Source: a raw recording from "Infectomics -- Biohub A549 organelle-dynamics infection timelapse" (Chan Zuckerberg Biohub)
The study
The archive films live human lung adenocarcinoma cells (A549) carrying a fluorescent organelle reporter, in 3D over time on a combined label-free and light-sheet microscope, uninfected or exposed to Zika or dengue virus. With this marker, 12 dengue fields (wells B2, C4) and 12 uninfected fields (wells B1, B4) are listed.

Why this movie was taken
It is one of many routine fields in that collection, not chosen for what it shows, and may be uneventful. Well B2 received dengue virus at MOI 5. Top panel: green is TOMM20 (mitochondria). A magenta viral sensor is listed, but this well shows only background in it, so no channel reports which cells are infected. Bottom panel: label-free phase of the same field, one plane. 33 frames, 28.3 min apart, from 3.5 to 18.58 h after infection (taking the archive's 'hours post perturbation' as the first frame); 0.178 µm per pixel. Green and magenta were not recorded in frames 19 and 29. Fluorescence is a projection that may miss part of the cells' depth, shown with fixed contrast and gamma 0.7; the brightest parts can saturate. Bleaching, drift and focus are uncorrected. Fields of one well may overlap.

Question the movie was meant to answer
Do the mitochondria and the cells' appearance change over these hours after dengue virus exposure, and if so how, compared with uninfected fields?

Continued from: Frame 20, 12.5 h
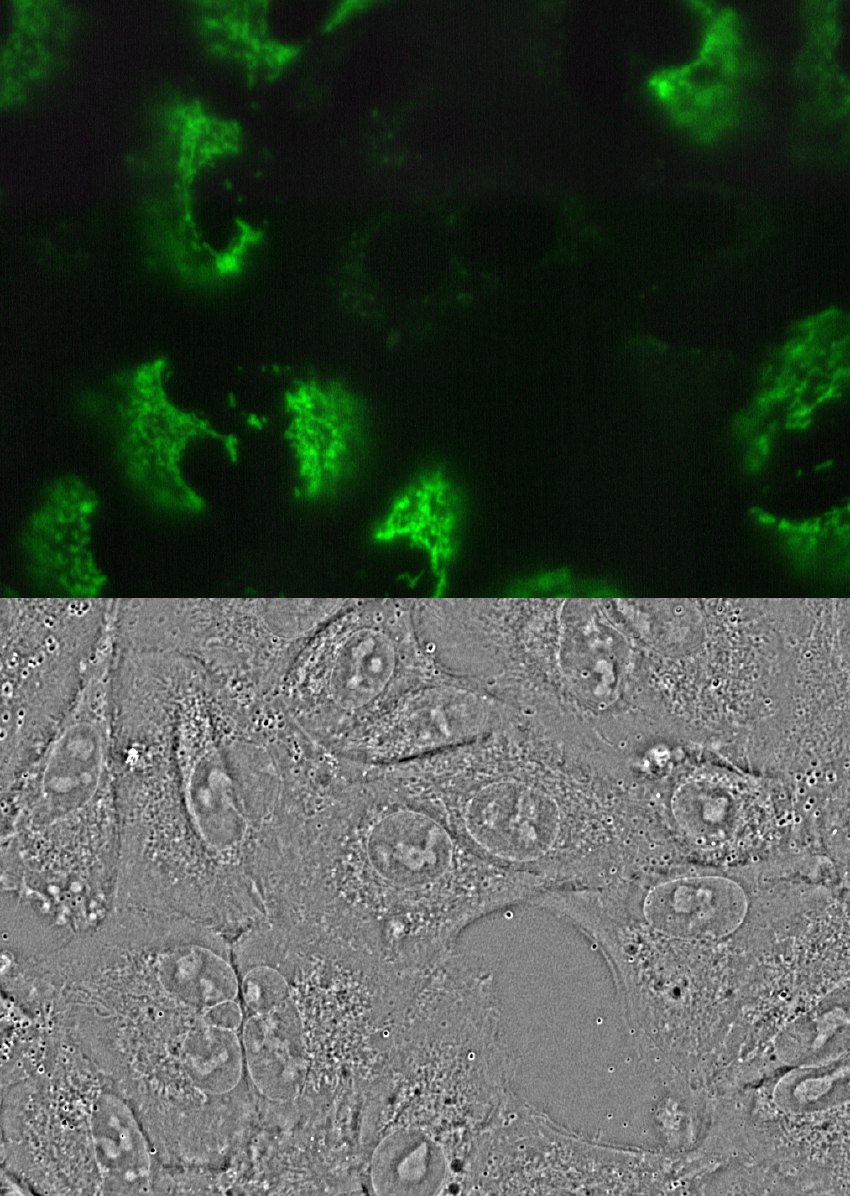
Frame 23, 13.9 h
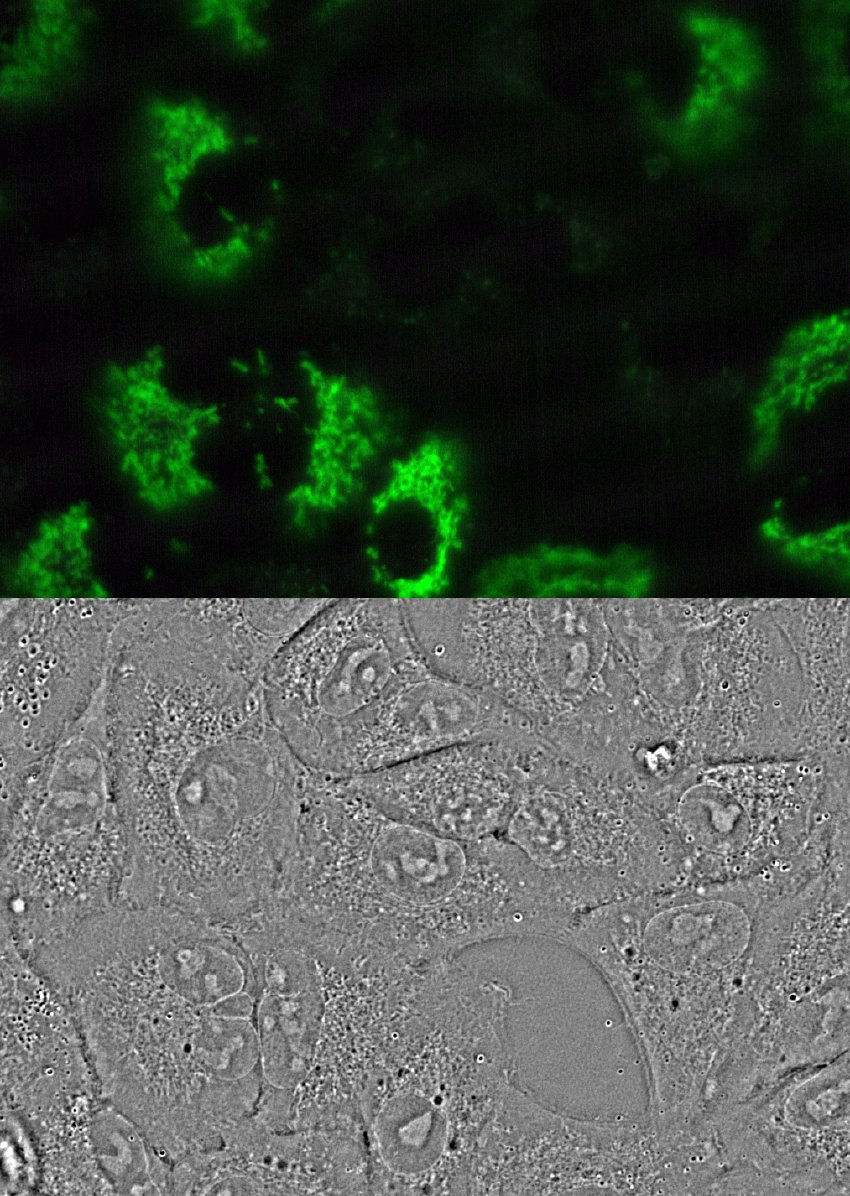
A second cell divides near the centre of the island, just below the earlier daughters. Its nucleus is intact at 12.5 h; by 12.9 h the outline is gone and the cell has pulled up into a thick dome, leaving fine strands to its neighbour that are probably retraction fibres. A cleft splits it by 13.4 h, and two flattened daughters with small, irregular nuclei lie side by side by 13.9 h. Cell-cycle progression therefore continues here, though its infection status is unknown and its faint TOMM20 hides how mitochondria were shared.

In the bright cells, networks stay tubular. The strand between the pair's nuclei persists to 13.4 h, then appears as short pieces; local fission or movement out of depth is possible, but the main networks are unchanged. The cell entering from below has advanced slightly, and mitochondria now encircle its nucleus. The cell above the pair shows a broader nucleus, consistent with flattening or turning. The gap's lower corner fills after its ruffle subsides.

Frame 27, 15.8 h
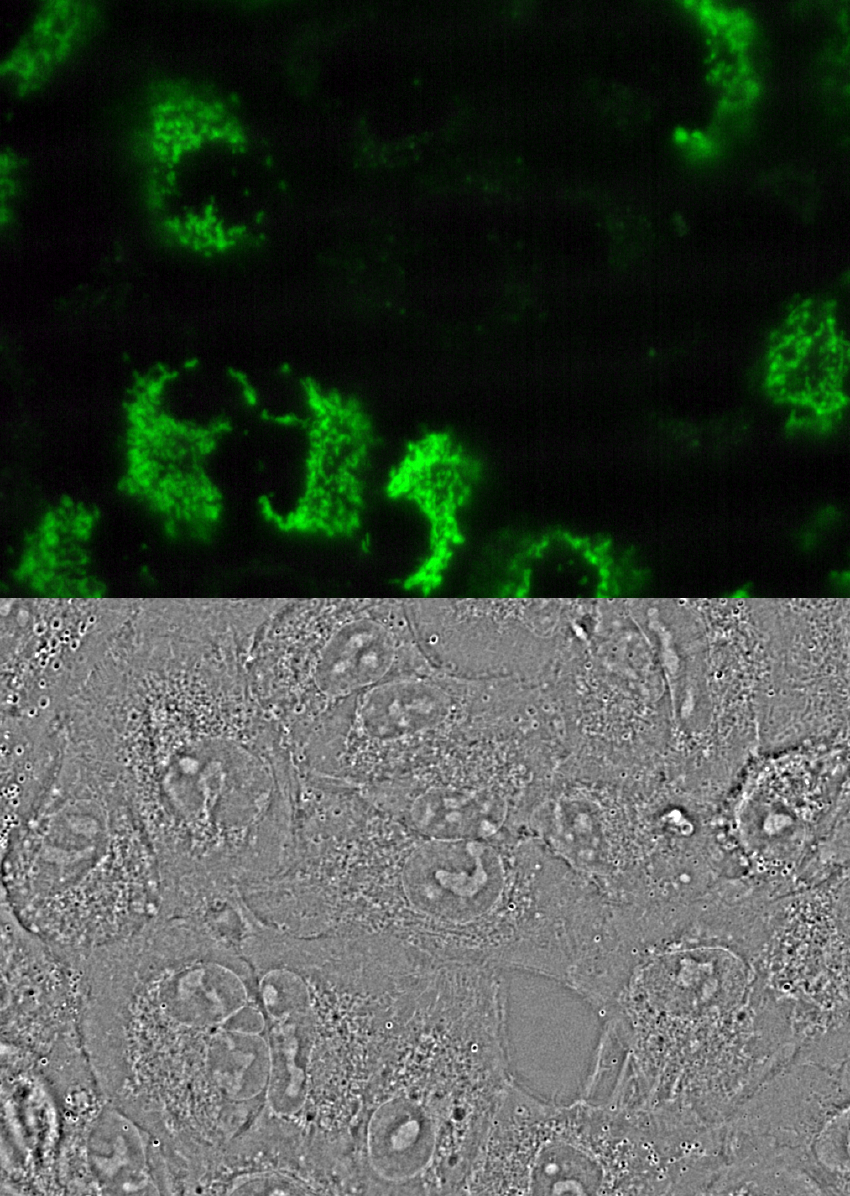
A third cell, at the field's upper edge above the second division, probably divides. Its nucleus loses clear nucleoli by 14.3 h; at 14.8 h the cell pulls in its margin, leaving bare substrate beside the earlier daughters, and at 15.3 h a rounded body is fringed by retraction fibres. By 15.8 h it has flattened around a smaller, re-forming nucleus. A second daughter would lie at or beyond the edge, so the division is likely rather than certain. The second division's daughters move apart with rounder, clearer nuclei, supporting productive division.

The central gap still closes, now from both sides: its upper corner fills, and the right-hand neighbour advances roughly 8 µm behind a thin margin with straight folds. The upper-left cell thickens at 14.3 h, with vesicles along its lower edge, then spreads broadly, suggesting contraction and re-adhesion. The compact cell pulls in again from 14.8 h and is thick and ruffled by 15.8 h, its nucleus intact; motility or stress remains possible.

Mitochondria remain tubular. Between the pair's nuclei, pieces re-form short branched tubules, then rearrange repeatedly. In the cell that entered from below, the ring opens into a crescent on the gap-facing side, probably through repositioning. I see no general fragmentation or sustained elongation attributable to dengue.

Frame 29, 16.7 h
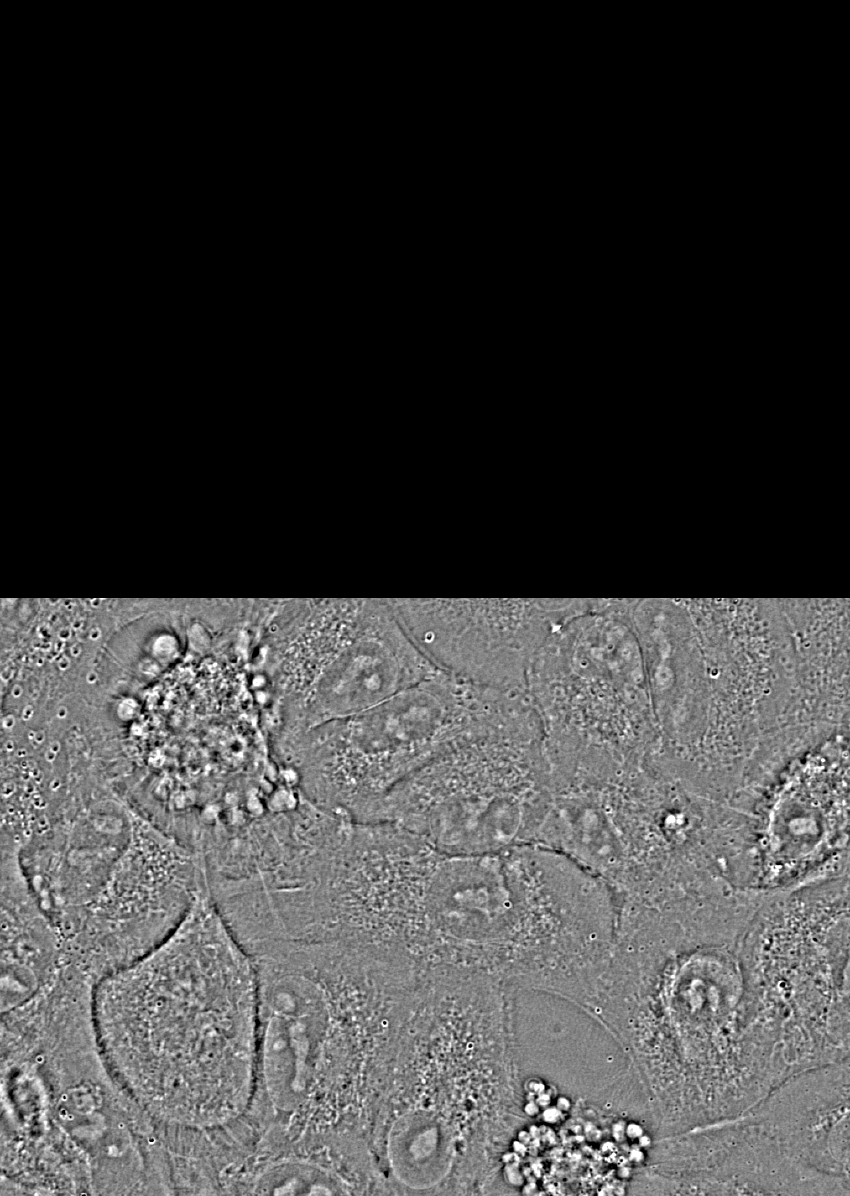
Two cells now appear to be dying, the first clear injury in this field, and both collapse within the same half hour. In the cell above the lower pair, the nucleus still spans about 19 µm at 16.2 h, as at 15.8 h, so no nuclear shrinkage precedes the collapse. The lower arm of its mitochondrial crescent has by then broken into scattered pieces over the nucleus, while its TOMM20 holds level relative to the pair. By 16.7 h the cell has contracted into a mass covered in blebs. This suggests apoptosis, with actomyosin contraction driving the blebbing, though no caspase marker confirms it. A cell at the gap's lower border, its nucleus intact at 16.2 h, also becomes a blebbing cluster, leaving strands to its neighbour. Dengue could contribute, but light damage or reporter stress are alternatives, since both cells carried visible TOMM20.

The pair's left cell instead rounds into a smooth-edged dome with retraction fibres and no visible nuclei, having kept them until 16.2 h; mitotic entry is likely, and its several nuclear compartments make an abnormal division possible. Its tubules still encircled a nucleus at 16.2 h. Mitochondria were not recorded at 16.7 h, so their state in the dying or rounding cells is unknown.

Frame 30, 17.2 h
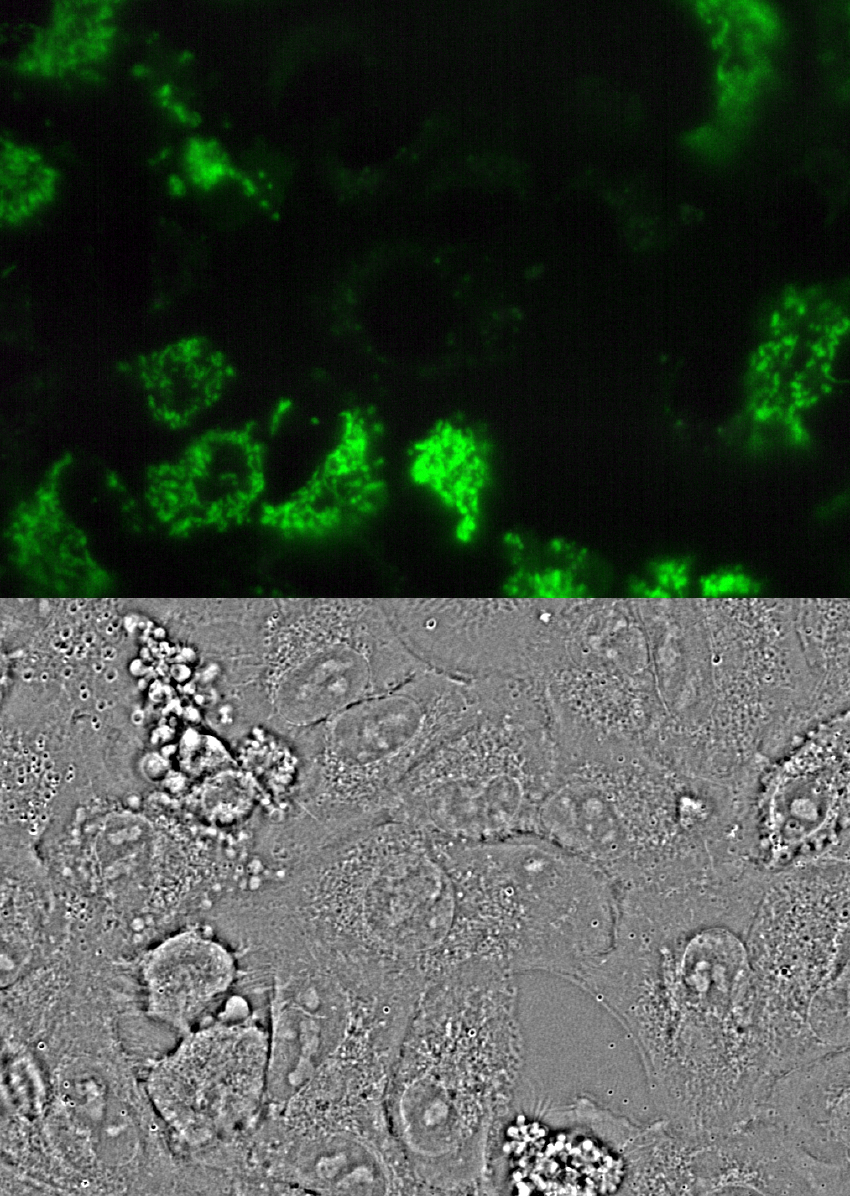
The pair's left cell has divided, confirming that its rounding was mitotic entry. Its dome is now two separate bodies, still fringed by retraction fibres, with a smooth bleb between them. The lower daughter is clearly larger, so the division looks unequal, perhaps because of the parent's several nuclear compartments, although tilt could exaggerate this. Both daughters inherited mitochondria: short TOMM20-labelled pieces and tubules surround a dark central region, probably the re-forming nucleus. In other cells, CDK1-driven DRP1 fission shortens mitochondria during mitosis, so their short form here needs no viral explanation.

The dying cell above breaks down into a trail of blebs and vesicles, and its former crescent is now a structureless TOMM20 clump with scattered dots. This strengthens the case for apoptosis, still without a caspase marker. The dying cell at the gap's lower border remains a blebbed cluster with rounded mitochondrial clumps. Nearby intact cells, including the pair's right cell, keep tubular networks, so collapse is confined to the dying cells.

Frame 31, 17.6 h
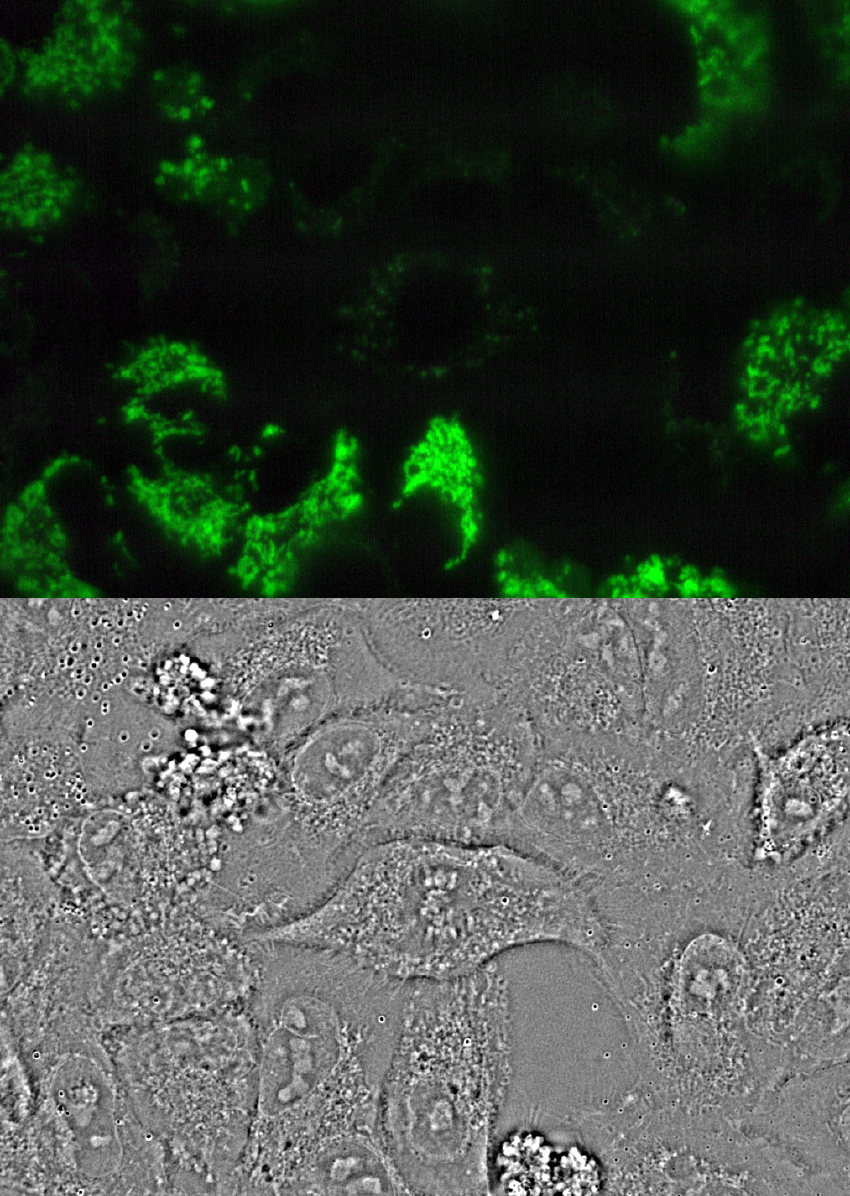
Another cell, above the central gap, has probably entered mitosis. Its broad round nucleus at 17.2 h has lost its outline by 17.6 h, leaving a column of irregular clumps that fits condensed chromosomes gathering on a spindle. The cell has pulled into a thick spindle shape, leaving retraction fibres and exposing substrate along its borders, so the central gap widens again. Its faint TOMM20-labelled pieces ring the chromosome region.

The unequal daughters have flattened quickly against each other, their retraction fibres largely gone, consistent with re-adhesion after division. Their mitochondria shift from rings into one-sided bands with tubules between them, so mitotic fragmentation did not persist; their nuclei are still indistinct.

The dying cell above them condenses into two granular clusters with only clumps of TOMM20, and the one at the gap's lower border becomes more compact, both fitting continuing apoptosis. Neighbouring intact cells keep tubular networks, so injury and division coexist without a field-wide mitochondrial response.

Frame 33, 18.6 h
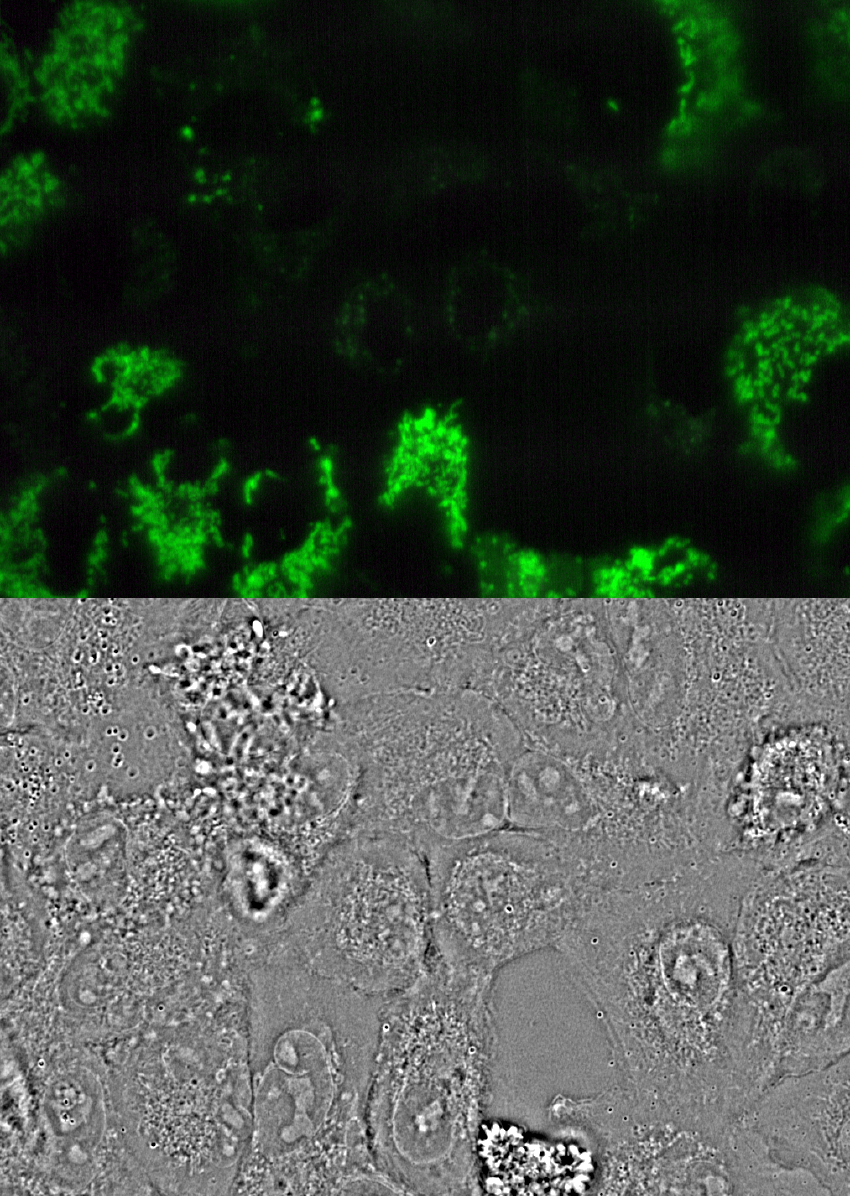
The cell above the gap has completed mitosis quickly, confirming the earlier call. By 18.1 h it is two rounded, blebbing bodies joined at a narrow furrow, each with a bar of condensed chromosomes; by 18.6 h they are flat daughters in contact, with TOMM20 faintly ringing each re-forming nucleus. Actomyosin relaxation and renewed adhesion probably drive this spreading. The central gap follows the division, opening to about 500 µm² as the cell rounds and narrowing to about 400 µm² as the daughters spread.

The earlier unequal daughters keep dense mitochondria; the lower one's network sends short projections outward, and the upper one now has a visible nucleus. The pair's right cell retains tubules around its lobed nucleus.

The dying cell above them loosens into vesicles and its TOMM20 falls to scattered dots, suggesting late disintegration. A refractile body beside it may be a fragment or another rounded cell. The compact cell rounds and blebs further, so stress remains possible.

By 18.6 h, surviving cells show no general mitochondrial change; whether dengue contributed to the deaths cannot be decided here without an infection marker.

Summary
A549 cells crawl and spread by actin-driven protrusion and renewed adhesion, while mitochondria, outlined by TOMM20, are carried and rearranged around nuclei. The island narrowed its central gap through repeated ruffling, advance and partial retreat, from roughly 2,500 µm² at 3.5 h to about 200 µm² at 16.2 h; it reopened to about 500 µm² at 18.1 h as a bordering cell rounded for mitosis. In the brightly labelled cells, mitochondria shifted between crescents, rings and one-sided masses but mostly stayed as dense networks of short tubules. Four cells divided within view, seen as two bodies by 9.2, 13.4, 17.2 and 18.1 h, and their daughters flattened again; another at the field's upper edge probably divided at about 15.3 h. Two other cells contracted and blebbed between 16.2 and 16.7 h. In the one above the lower pair, part of the mitochondrial crescent had broken into pieces by 16.2 h, with the nucleus still full-sized; its TOMM20 then fell by about two-thirds to clumps and dots. This probably was apoptosis. Clear injury was therefore late and confined to a few cells.

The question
This movie answers partly. Cell appearance changed through spreading, division and two late deaths, but surviving bright cells showed no sustained mitochondrial elongation, fragmentation or collapse. Typical mitochondrial pieces measured about 3.0 µm at 3.5 and at 18.6 h; three uninfected fields measured 2.8–3.7 µm at first and about 3.2–3.3 µm at the end. The same measure fell to about 1.4 µm in the dying cell, so it can detect collapse. The separate short rods in the right-hand bright cell at 18.6 h also occur in uninfected cells then, so they are not evidence of infection. Uninfected fields likewise spread, rounded and divided. None of the three showed a cell breaking down into blebs, whereas two other fields of this dengue well each showed at least one, at about 15 to 18.6 h. That difference fits a dengue effect, but it rests on few cells from one well per condition, so well, light and reporter stress remain alternatives. Infected cells are unmarked and filming ended early: in A549 cells at MOI 10, dengue caused no significant cytotoxicity at 24 h [PMC4696832].

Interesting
1. The pair's left cell carried two nuclei and a small nucleus-like compartment (9.2 and 12.5 h), then split unequally (17.2 h). This may be an abnormal division that missegregates chromosomes; the division is certain, the abnormality only plausible. Chromatin and spindle labels, with daughter DNA content, would test it.

2. Two cells with visible TOMM20 collapsed within the same half hour (16.2 to 16.7 h), each with an intact nucleus just before, and one with partly broken-up mitochondria. This could mean abrupt mitochondrial apoptosis or reporter or light vulnerability. I am sure of the timing, but the mitochondrial change rests on one frame and the cause is open. Caspase and membrane-potential sensors, dengue antigen staining, and unlit and uninfected controls would separate these.

3. A compact cell, probably the same throughout, rounded and blebbed by 4.9 h, showed a clear nucleus again by 8.2 h, flattened by 12.0 h, then contracted again. It may be surviving stress or switching motility modes; confidence is moderate. Finer time sampling with myosin and caspase reporters could tell.

